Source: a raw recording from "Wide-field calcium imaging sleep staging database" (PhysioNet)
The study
A collection of wide-field GCaMP recordings from 12 mice, acquired at 16.81 Hz and scored by the authors in 10 s epochs as wake, NREM sleep, REM sleep or artefact. It pairs cortical calcium movies with sleep-wake scores.

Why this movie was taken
It is one recording of many, not chosen for what it shows, and may be uneventful. The minute was picked to hold a change of state if there was one; here all six epochs are scored awake. The single grey-scale panel shows the whole dorsal cortex, with the front apparently up. GCaMP reports calcium: mid-grey is baseline, white +2.1%, black -2.1%; outside the brain is also black. Contrast is fixed within this movie but set separately for each movie. There are 504 frames for 0 to 60 s (about 0.12 s each), each the mean of 2 raw frames, enlarged 4-fold. Scale is not recorded and no stimulus is mentioned. Single cells are not resolved. The whole-brain mean appears to have been removed, so shared slow waves are hidden and regions can look opposed.

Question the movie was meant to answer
How does calcium signal vary across the dorsal cortex over this minute, where and when, and how does it relate to the scored state?

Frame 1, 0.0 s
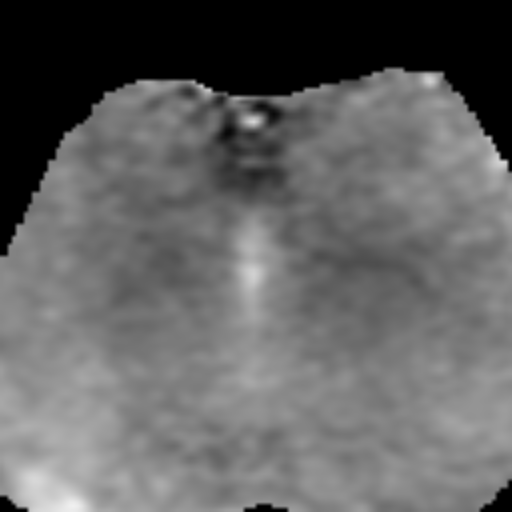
The mouse's dorsal cortex is being watched as two hemispheres joined at the midline, with frontal and motor areas at the front, somatosensory areas in the middle and to the sides, and retrosplenial and visual areas behind. When neurons fire, calcium enters through voltage-gated and synaptic channels and GCaMP brightens, so each pixel pools cell bodies, dendrites and axons from many neurons. In other work, NREM sleep brings large, slow, shared swings as neurons alternate between firing and silence, whereas waking brings smaller, more regional activity tied to movement, whisking and sensation. The recording asks how these patterns track behavioural state; this minute is scored awake throughout.

At this instant most of the cortex sits close to baseline, with no large active domain. The central part of both hemispheres is slightly below the brain-wide mean, and the apparently left posterolateral edge is above it, which may be visual or auditory cortex or an edge effect. Because the mean is removed, these are relative differences. The strongest contrast, a raised midline strip and a mottled low patch at its front, follows the sagittal sinus and frontal veins, so blood volume or slight brain motion probably contributes more than spiking. The thin, curved low line across the right hemisphere is probably also a vessel. One frame cannot confirm wakefulness.

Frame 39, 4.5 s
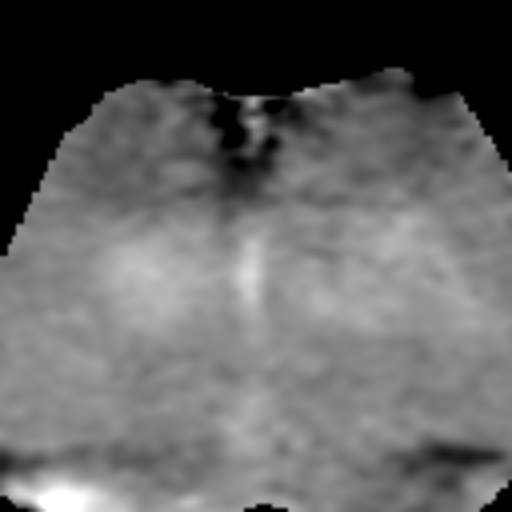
Sensorimotor cortex in both hemispheres rises after about four seconds near baseline, but the veins and margins of the brain are disturbed at least as early. The weak central dip seen at the start fades, and the cortex stays fairly even through 3.8 s; by 4.5 s broad patches on either side of the midline, probably limb and trunk somatosensory cortex with adjoining motor cortex, stand about 0.5–0.8% above the mean while frontal areas fall below it. Such a fast, bilateral rise would fit the mouse moving: motor output and returning touch and body-position signals drive firing, and calcium enters. The frontal fall may be only relative, because the mean is removed.

Movement of the brain itself is a strong alternative or companion. A sharp low streak appears along the right posterior margin at 4.2 s, perhaps over a transverse sinus, the sagittal sinus brightens at 4.3–4.4 s, and only then do the sensorimotor patches peak, so displacement begins with the rise or slightly before it. The right frontal edge has dropped out by 4.5 s. The bright left posterior corner faded and returned beside one of these streaks, so an edge or vessel effect now seems likelier than visual or auditory activity. Behaviour was not shown, so movement remains a guess.

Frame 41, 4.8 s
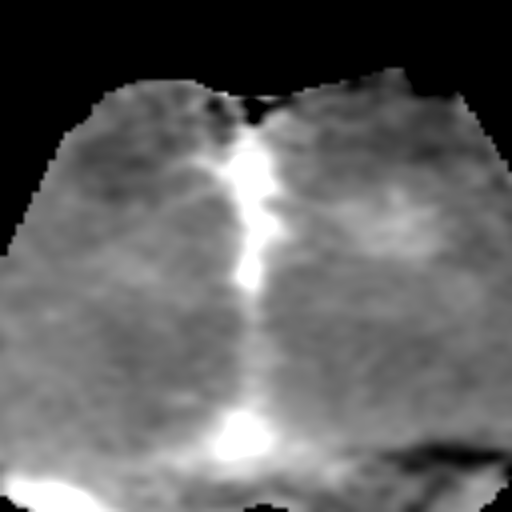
The large draining veins, rather than cortical neurons, dominate this interval. By 4.7 s the front of the midline has lost its low patch, and by 4.8 s the superior sagittal sinus is far above baseline, with fine side branches like tributary veins and a second bright focus near its posterior confluence. Spiking in medial cortex would be expected to spread into tissue beside the midline, not trace veins. The change takes about 0.3 s, too fast for ordinary activity-driven dilation, so a sudden body movement or strain probably shifted the brain or changed venous filling. Less blood would absorb less light, but any haemoglobin correction could reverse that sign.

The bilateral sensorimotor rise meanwhile breaks up: the left side fades, while a patch persists in the right hemisphere, perhaps forelimb or adjoining motor cortex. That patch could still be neuronal. Part of the wider fall may come from mean removal as the sinus brightens. This strengthens the earlier movement reading, though behaviour remains unseen.

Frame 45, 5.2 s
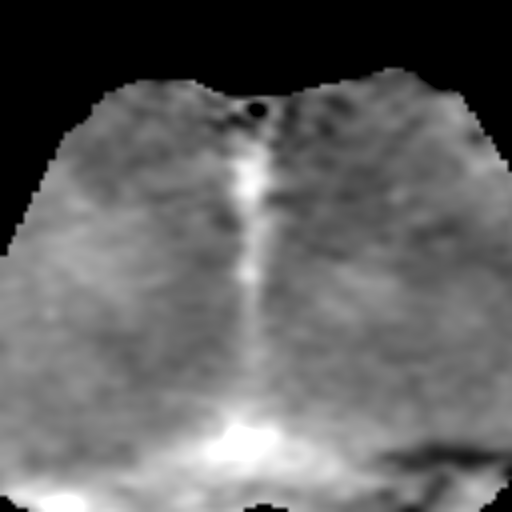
The mechanical or venous disturbance is partly recovering, while sensorimotor activity seems to shift between hemispheres. The front of the sagittal sinus loses most of its excess, and its side branches, within about 0.1 s, rebounds briefly near 5.0 s, then settles still above baseline. This abrupt, uneven recovery fits the brain or its venous blood shifting back better than calcium clearing from neurons. Signal near the posterior confluence persists and spreads sideways, perhaps because venous filling recovers more slowly there.

The right sensorimotor patch fades by 5.0 s, leaving a weaker area nearer the midline and farther back, while a left patch, probably forelimb or adjoining somatosensory cortex, peaks and then spreads and dims. Limbs moving in turn could produce this, but such a fast fall is near the limit of GCaMP decay, so motion or mean removal may contribute. The curved right-hemisphere vessel reappears, showing that vascular contrast still mixes with the neuronal signal.

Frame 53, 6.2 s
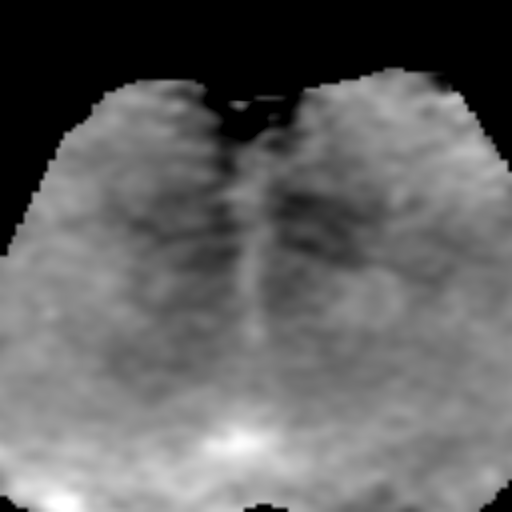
The disturbance in the large veins is subsiding while medial frontal cortex falls below the mean on both sides. The sagittal sinus fluctuates but stays high until about 5.8 s, then drops most of the way to baseline by 6.2 s. The streaks along the posterior margin fade over the same period, so the brain or its venous blood is probably settling back, although the front of the midline turns sharply low and the posterior confluence remains raised.

From about 5.7 s, paired low areas deepen beside the sinus, probably over secondary motor cortex. Neurons there may be firing less as a movement ends. However, vein-like lines cross these areas, and a delay of over a second after the sensorimotor rise would also suit incoming blood absorbing light.

The left sensorimotor patch strengthens again before fading, while a compact right patch, perhaps hindlimb cortex, persists. Their overlap around 5.7–5.8 s weakens my earlier suggestion of limbs moving in turn.

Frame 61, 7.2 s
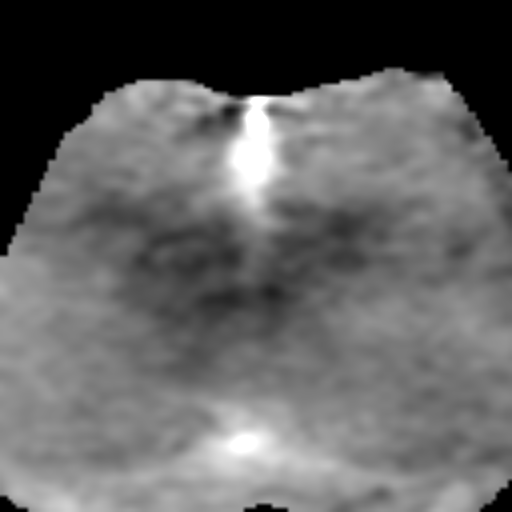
The cortex beside the midline stays low for more than a second while the front of the sagittal sinus swings from far below the mean to far above it. The low front deepens at 6.3 s, shrinks by 6.7 s, then reverses to a bright core by 7.0–7.2 s. This swing in under a second, confined to the vein, probably reflects brain displacement or changing venous filling rather than spiking, so the disturbance was not simply settling at 6.2 s, as I suggested.

The medial low areas change more slowly, spreading backward and sideways from probable secondary motor toward primary motor and limb cortex. Branching low lines sharpen within them until about 6.8 s, then blur. Blood arriving after the 4.5 s sensorimotor rise could produce this, with haemoglobin absorbing light, though reduced firing may contribute. The bright sinus is too small for mean removal to explain the low area.

The right sensorimotor patch loses its clear outline, while the posterior confluence stays raised, suggesting separate local causes along the sinus.

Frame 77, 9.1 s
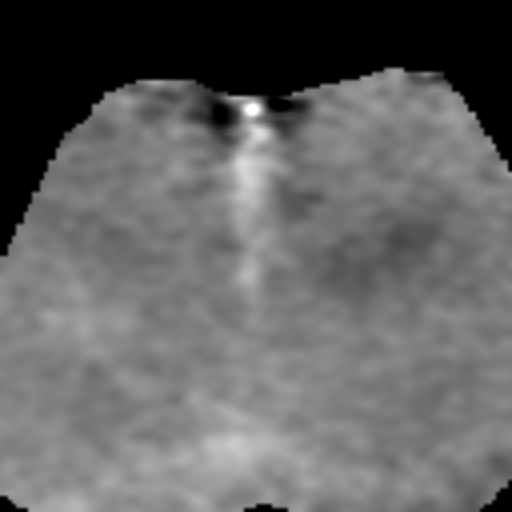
Sensorimotor cortex is deepest in its dip near 7.4–7.9 s, about 1% below the mean, and returns over the next second while the large veins lose their excess more slowly. The low area weakens at 8.1 s, comes back at 8.3 s as two compact, smooth patches in probable limb cortex without the earlier branching detail, then fades. Left frontolateral cortex, about 0.7% low at 7.9 s, recovers by 8.7 s without a matching right-sided dip. A blood-volume change washing out after the earlier activity could explain the overall recovery, although neurons regaining their usual firing rate could look similar, and the brief weakening is quick for blood. The left side clears first, leaving a low patch in the right hemisphere, probably forelimb or adjoining motor cortex. Mean removal would not make one side lag, so blood or firing there probably recovers more slowly.

The sagittal sinus dims unevenly but keeps a thin raised line running backward. The posterior confluence stays far above baseline to about 8.5 s, with a thin raised line leading forward from it into the left hemisphere, probably a tributary vein, and is fading by 9.1 s. Their shared decline favours common venous drainage. Sharp low spots flanking the bright front tip at 9.1 s suggest slight displacement there persists.

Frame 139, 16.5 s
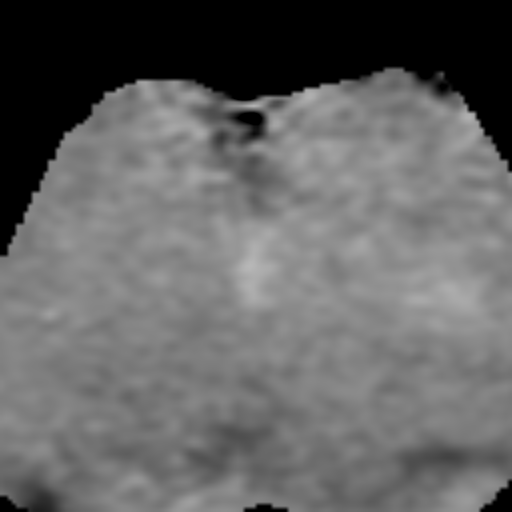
Limb sensorimotor cortex rises briefly in both hemispheres and then falls into a strong paired dip, this time without a surge of the sagittal sinus. The right-sided low patch clears by 9.5 s, when a dark streak crosses the right posterior margin and the left posterior corner jumps up, so the brain probably shifts. Paired patches then reach about +0.5% at 9.9 s, fade within 0.3 s, and from 10.5 s the same region turns low, about 0.8–1.0% below the mean on both sides at 10.9–11.2 s, while frontolateral cortex rises. The order and delay of about a second repeat the first episode. A movement followed by incoming blood or reduced firing could explain it, though no movement was seen. The sinus was not bright at the peak, so the dip does not need a sinus surge.

The dip eases through 12–14 s, returns weakly at 15.3 s, more clearly on the right, and has cleared by 16.5 s. Matching areas could dip together because callosal connections and shared arousal inputs coordinate firing, but slow changes in vessel tone could look the same. At 16.5 s a fainter streak returns along the right posterior margin as right lateral and limb cortex rise slightly, so small shifts of the brain recur. Nothing here indicates departure from the scored wakefulness.

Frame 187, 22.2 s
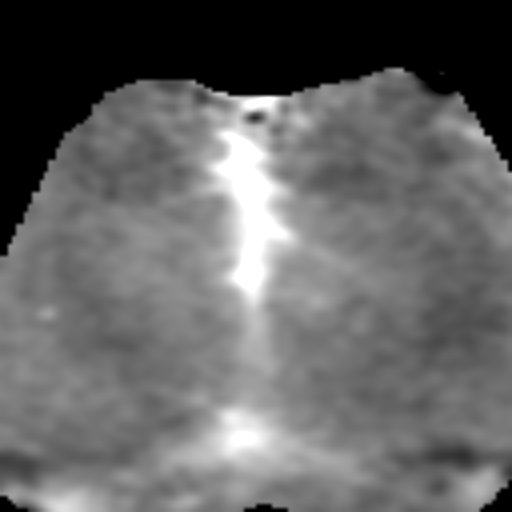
The draining veins undergo a second large disturbance, closely resembling the one at 4.8 s, and limb sensorimotor cortex rises as it starts. Before it, frontolateral cortex is the active region: it rises on both sides to about 0.7% above the mean at 18.5 s while right limb cortex dips, and on the left alone to about 0.8% near 20.5 s, with a right lateral area, possibly whisker cortex, raised at 19.3 s. Face or mouth movement could drive these rises, but none was seen, and the limb dip opposite them may be partly relative. A brief right frontal dip at 21.2 s passes at once.

At 22.1 s both limb patches reach about 0.4–0.5% in the same frame as the sinus begins to brighten and a dark streak crosses the right posterior margin; by 22.2 s the sagittal sinus and posterior confluence are far above baseline, a thin probable tributary is raised and the right frontal edge is low. The repeated pattern suggests a recurring body movement or strain. In other work, abdominal contraction in mice shifts the brain, which could also alter venous filling here. Frontal cortex falls on both sides only as the sinus surges, so displacement, blood or mean removal may contribute as well as reduced firing.

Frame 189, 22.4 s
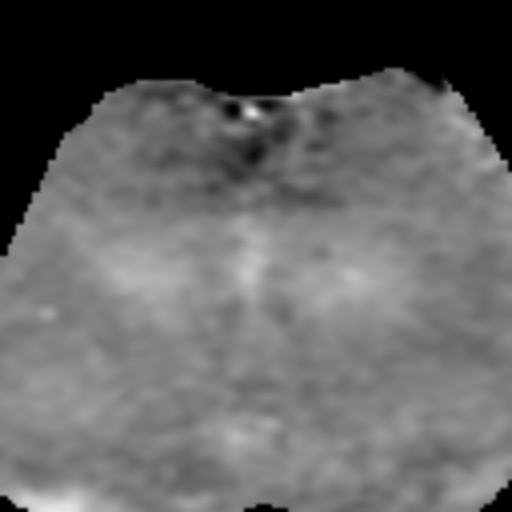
The large veins abruptly lose their excess signal while paired sensorimotor areas strengthen again. The sagittal sinus breaks into separate bright segments at 22.3 s, and by 22.4 s only a weak strip remains, with its front turned below the mean. The posterior confluence fades in step and the right frontal edge largely returns. A reversal within about 0.2 s suggests the brain or its venous blood springing back after a brief movement, and is too fast for GCaMP decay. The first episode took over a second to subside.

The limb patches, dimmed while the sinus was at its brightest, reappear on the left at 22.3 s, and by 22.4 s both sides stand about 0.5–0.6% above the mean, probably in limb cortex. Relaxing mean removal would lift the whole cortex, and lateral areas do recover somewhat, but its size here is only about 0.1–0.2%, so these local patches fit neurons responding to movement or returning sensation. Medial frontal cortex stays low although the sinus has faded, so mean removal cannot be the main cause; reduced firing, blood or residual displacement remains possible.

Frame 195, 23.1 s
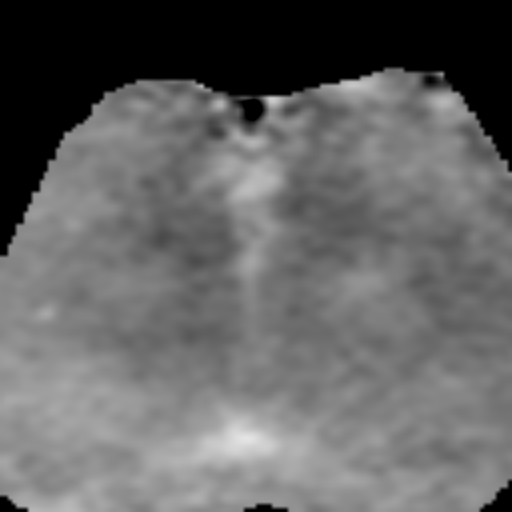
The large veins surge a second time as the sensorimotor response decays. The sagittal sinus, its right-hand tributary and the posterior confluence all jump well above the mean at 22.5 s. The sinus then fades unevenly through 22.9 s and stays weakly raised, while the confluence remains bright. The brain or its venous blood probably shifted again, perhaps with a repeated strain or limb movement.

The paired sensorimotor patches survive this surge, which supports a partly neuronal origin. The left patch largely fades by 22.8 s and the right by 23.1 s, a pace compatible with firing stopping and GCaMP calcium clearing. In the first episode it was the left hemisphere that stayed active longer, so neither side is consistently the last to fade.

By 23.0–23.1 s, low areas deepen beside the sinus, from probable secondary motor toward limb cortex. Coming about a second after the disturbance began, they repeat the earlier sequence and suit incoming blood absorbing light, though reduced firing remains possible.

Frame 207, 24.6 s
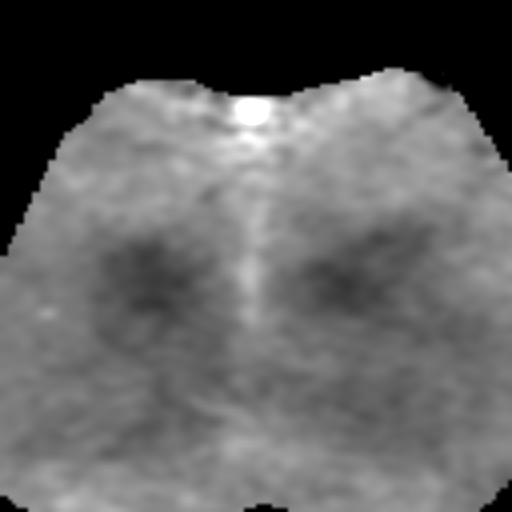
Limb sensorimotor cortex in both hemispheres falls well below the mean as the venous disturbance winds down. The low areas beside the sinus at 23.4 s shift backward and sideways and gather into two compact, smooth patches, deepest at 24.3 s and slightly weaker at 24.6 s. They lie roughly where activity rose at 22.4 s, and a fall about two seconds later suits neurovascular coupling: active neurons draw in blood, whose haemoglobin absorbs light. However, the patches weaken at 24.1 s and deepen within about 0.2 s, which is quick for blood, so reduced firing after movement, perhaps through local inhibition, may contribute.

Medial frontal cortex recovers to or above the mean, although some of this may be relative. The front of the sagittal sinus surges at 23.4–23.6 s, then its excess retreats to the tip, leaving a thin strip behind. The posterior confluence, still bright at 23.6 s, largely fades by 24.3 s, probably as venous filling or brain position recovers.

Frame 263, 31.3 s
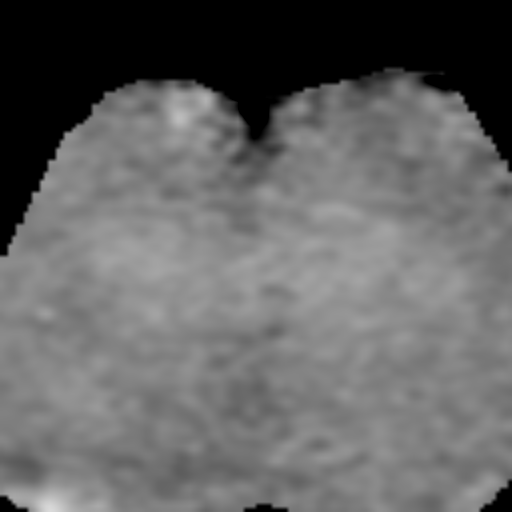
Limb sensorimotor cortex recovers from its deep dip, dips once more, and rises on both sides at the end of the interval. The paired low patches have cleared by 25.3 s, so whatever lowered them, blood or reduced firing, reversed within about a second. A shorter matching dip, about 0.5–0.6% below the mean, comes at 27.9 s without an obvious venous surge or a clear rise before it, so not every dip needs a preceding disturbance.

At 27.9 s a compact right lateral patch stands about 0.7% above the mean, probably in whisker or face somatosensory cortex, and a weaker right frontal area may be motor cortex. In other work, whisker sensory and motor areas are often active together, so whisking or facial touch could explain this, but neither was seen. The patch is gone by 29.0 s, and fainter frontolateral areas rise on both sides at about 30 s.

At 31.0 s limb cortex rises on the left, and by 31.3 s both sides stand about 0.4% above the mean. A dark streak crosses the right posterior margin at 31.0 s and the left posterior corner jumps up at 31.3 s, as in the larger episodes, but the sinus loses its raised strip instead of surging. This fits a small movement shifting the brain, with sensorimotor neurons firing, though no movement was seen.

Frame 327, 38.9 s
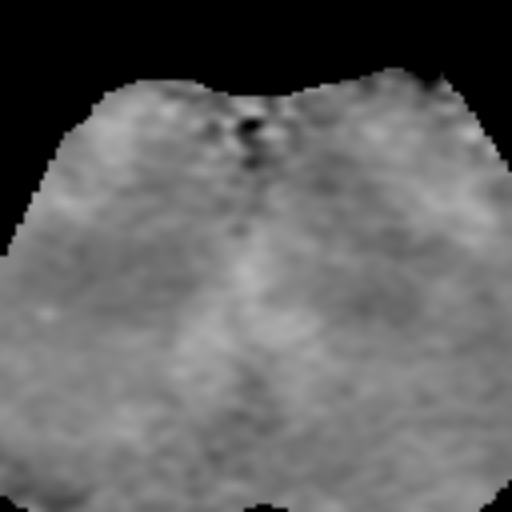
Limb sensorimotor cortex falls from its rise into a paired dip, and activity then shifts between regional networks with no large venous surge. The left side drops first, from 31.7 s, while a right lateral patch stays raised; the right follows by 32.4 s and both lie 0.5–0.8% below the mean at 32.4–32.7 s, just over a second after the rise. The left clears by 33.8 s and the right more slowly. This rise-then-dip order repeats the earlier episodes, so incoming blood or reduced firing remains likely.

Posterior cortex, probably visual, is modestly raised on the left at 33.8 s and on both sides at 35.1 s. Right frontal cortex drops briefly at 35.3 s and a right lateral patch, probably whisker cortex, is raised at 35.8 s. Frontolateral areas, perhaps face or mouth cortex, rise strongly on both sides at 37.1–37.3 s as right limb cortex dips.

By 38.9 s the raised midline strip widens into paired lobes in tissue beside the sinus, probably retrosplenial or adjoining medial cortex, as sensorimotor areas dip weakly. This spread beyond the vein favours neuronal firing. In other work, medial and sensorimotor networks often oppose each other during quiet waking, but mean removal can exaggerate that, and slow blood changes remain possible.

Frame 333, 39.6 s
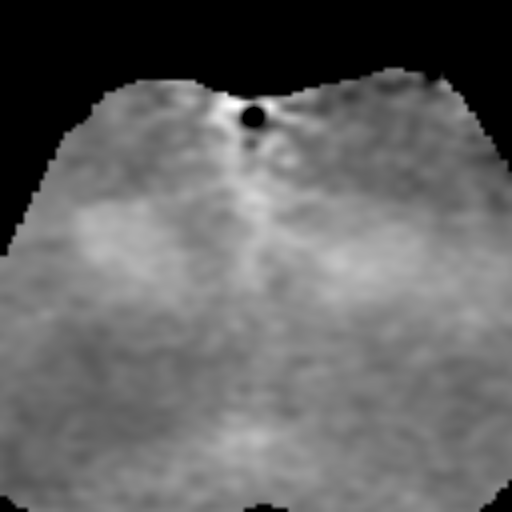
Limb sensorimotor cortex switches from a weak dip to a rise in both hemispheres, and the large veins begin to brighten again. The medial lobes lose their outline by about 39.1 s, too quickly for the slow blood change I allowed at 38.9 s. Activity then appears beside the midline on the right, broadens sideways, and by 39.4 s is matched by a left patch, probably limb somatosensory with adjoining motor cortex, while posterior cortex falls below the mean. This bilateral rise again fits motor output and returning sensation, but no movement was seen.

By 39.6 s the sinus and posterior confluence are raised and frontal cortex dips, more strongly on the right, as in the two earlier episodes. The sensorimotor rise starts before this venous change, which favours a neuronal contribution. However, the patches and the posterior dip weaken at 39.5 s and return within about 0.1 s, too fast for GCaMP alone, so brain displacement or blood probably adds to the signal.

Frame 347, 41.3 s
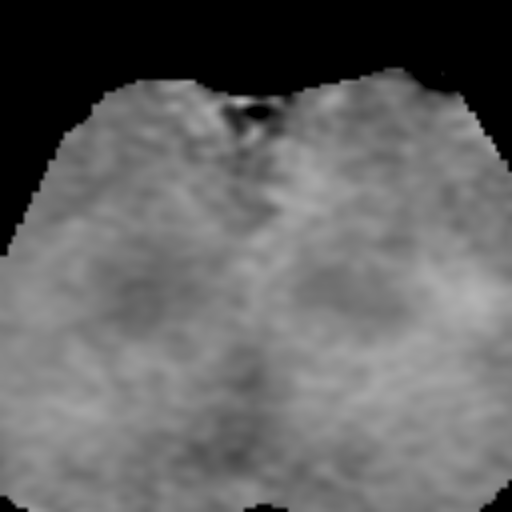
Limb sensorimotor activity ends quickly, and only a weak, uneven dip follows. The paired patches are nearly gone by 39.8 s, along with the posterior dip and most of the raised confluence, while the frontal dip clears by about 40 s. Tissue beside the midline, probably retrosplenial or adjoining medial cortex, rises again at 39.6–39.8 s and at 40.1 s, as lateral sensorimotor areas turn slightly low. The venous brightening I likened to the earlier episodes therefore did not grow into a large surge.

After a nearly even cortex at 40.7 s, broad low areas appear at 41.0 s and narrow by 41.3 s to two faint patches, probably limb cortex, about 0.2–0.5% below the mean. This is far shallower than the dip near 24.3 s, which passed 1%, although the rise before it was just as large. A rise alone therefore does not set the size of the dip; how much the animal moved, or how much the brain shifted, may matter more.

A right lateral patch, probably whisker or face cortex, rises to about 0.5% at 41.0–41.3 s, perhaps with whisking. The frontal midline reverses from high to low within 0.3 s as the posterior midline, over retrosplenial cortex or the sinus, falls, so displacement or venous change probably contributes.

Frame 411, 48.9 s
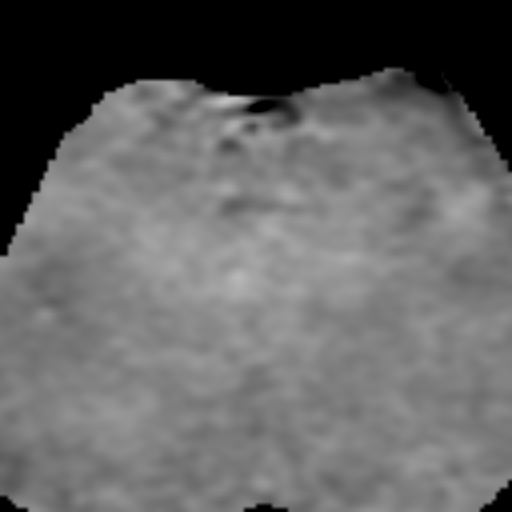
Limb sensorimotor cortex dips clearly in both hemispheres, and motor and frontolateral cortex then becomes active for about two seconds. The limb area stays slightly raised from 41.7 to 42.4 s, more on the right. At 43.2–43.4 s two compact patches lie about 0.5–0.7% below the mean, deeper on the left, while the right lateral area, probably whisker or face cortex, stands about 0.5% above it. The dip follows no sharp rise or venous surge, so reduced firing is at least as likely as incoming blood.

Broad areas rise on each side at 43.6–44.4 s, probably in motor and face or forelimb sensory cortex, and by 45.1 s the right area is stronger and reaches farther sideways. Facial movement or whisking could drive this, but neither was seen. The areas' breadth and smoothness, with no large venous surge, favour neuronal firing over displacement.

Frontolateral cortex rises modestly on both sides at 47.8 s. From 48.2 s limb sensorimotor cortex rises, first on the right, and reaches about 0.5–0.7% at 48.5 s with the left following, while right frontal cortex falls about as far below the mean. By 48.9 s the rise has weakened. The sinus brightens only slightly and no dark posterior streak appears, so this looks more neuronal than the large episodes.

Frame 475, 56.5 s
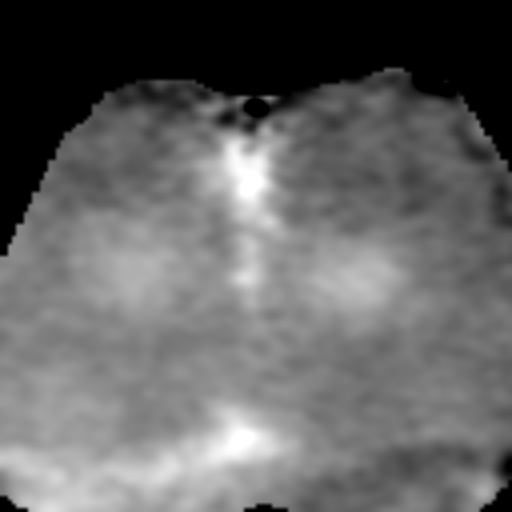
The draining veins surge a third time, and sensorimotor cortex rises in both hemispheres just before them. Earlier, from 51.9 to 52.6 s, frontolateral cortex rises on both sides to about 0.6–0.8% while the front and back of the midline fall below the mean. Activity then moves backward into limb and forelimb sensorimotor cortex, first on the right at 53.1 s and on both sides at 53.8 s, about 0.7% above the mean, with frontolateral cortex raised again near 54.4 s. The limb rise fades by 55.1 s without a following dip and without a dark posterior streak, so the dips may need a real body movement or brain shift rather than sensorimotor activity alone. Fuller veins absorbing more light could lower the midline.

At 55.9 s limb cortex rises on both sides to about 0.6–0.9% as a dark streak crosses the right posterior margin; the sagittal sinus and posterior confluence jump only at 56.2 s, about a quarter of a second later. Sensorimotor activity thus leads the venous surge, as motor output or early sensation would. By 56.5 s the paired patches stand in probable limb cortex, frontal cortex is low, and a raised band follows first the right and then the left posterior margin within 0.1 s. That alternation suggests the brain tilting or shifting sideways with a body movement, though left visual activity could contribute.

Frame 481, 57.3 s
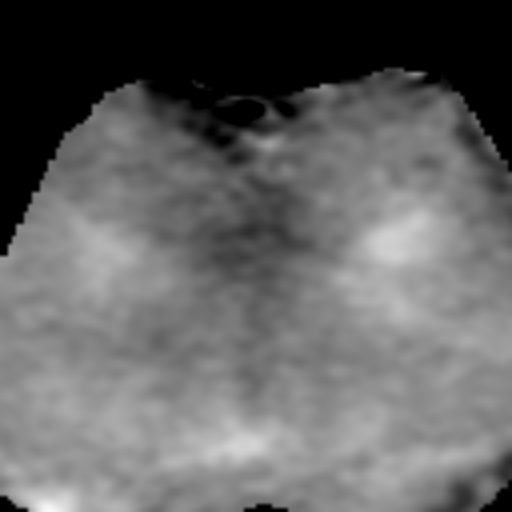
Sensorimotor activity persists and shifts sideways and forward in both hemispheres while the third venous surge collapses. The paired patches strengthen by 56.7 s. The right one then broadens, and by 57.3 s it is concentrated farther forward and to the side, with a weaker left counterpart, so activity may be passing from hindlimb toward forelimb cortex as a movement unfolds. They outlast the sinus signal, which favours a neuronal contribution, although the growing medial low may erase their inner edges and exaggerate the shift.

The sinus loses its excess from back to front, rebounds at its front at 57.0 s and is nearly gone by 57.3 s, while the confluence fades later. The left posterior band gives way to a low streak by 56.7 s, too fast for GCaMP decay, so brain displacement now seems likelier than the visual activity I allowed.

From 57.1 s medial frontal cortex falls on both sides and across the midline, repeating the earlier sequence. Incoming blood or reduced firing could contribute, and the sinus brightness has gone, so mean removal against it cannot explain the fall.

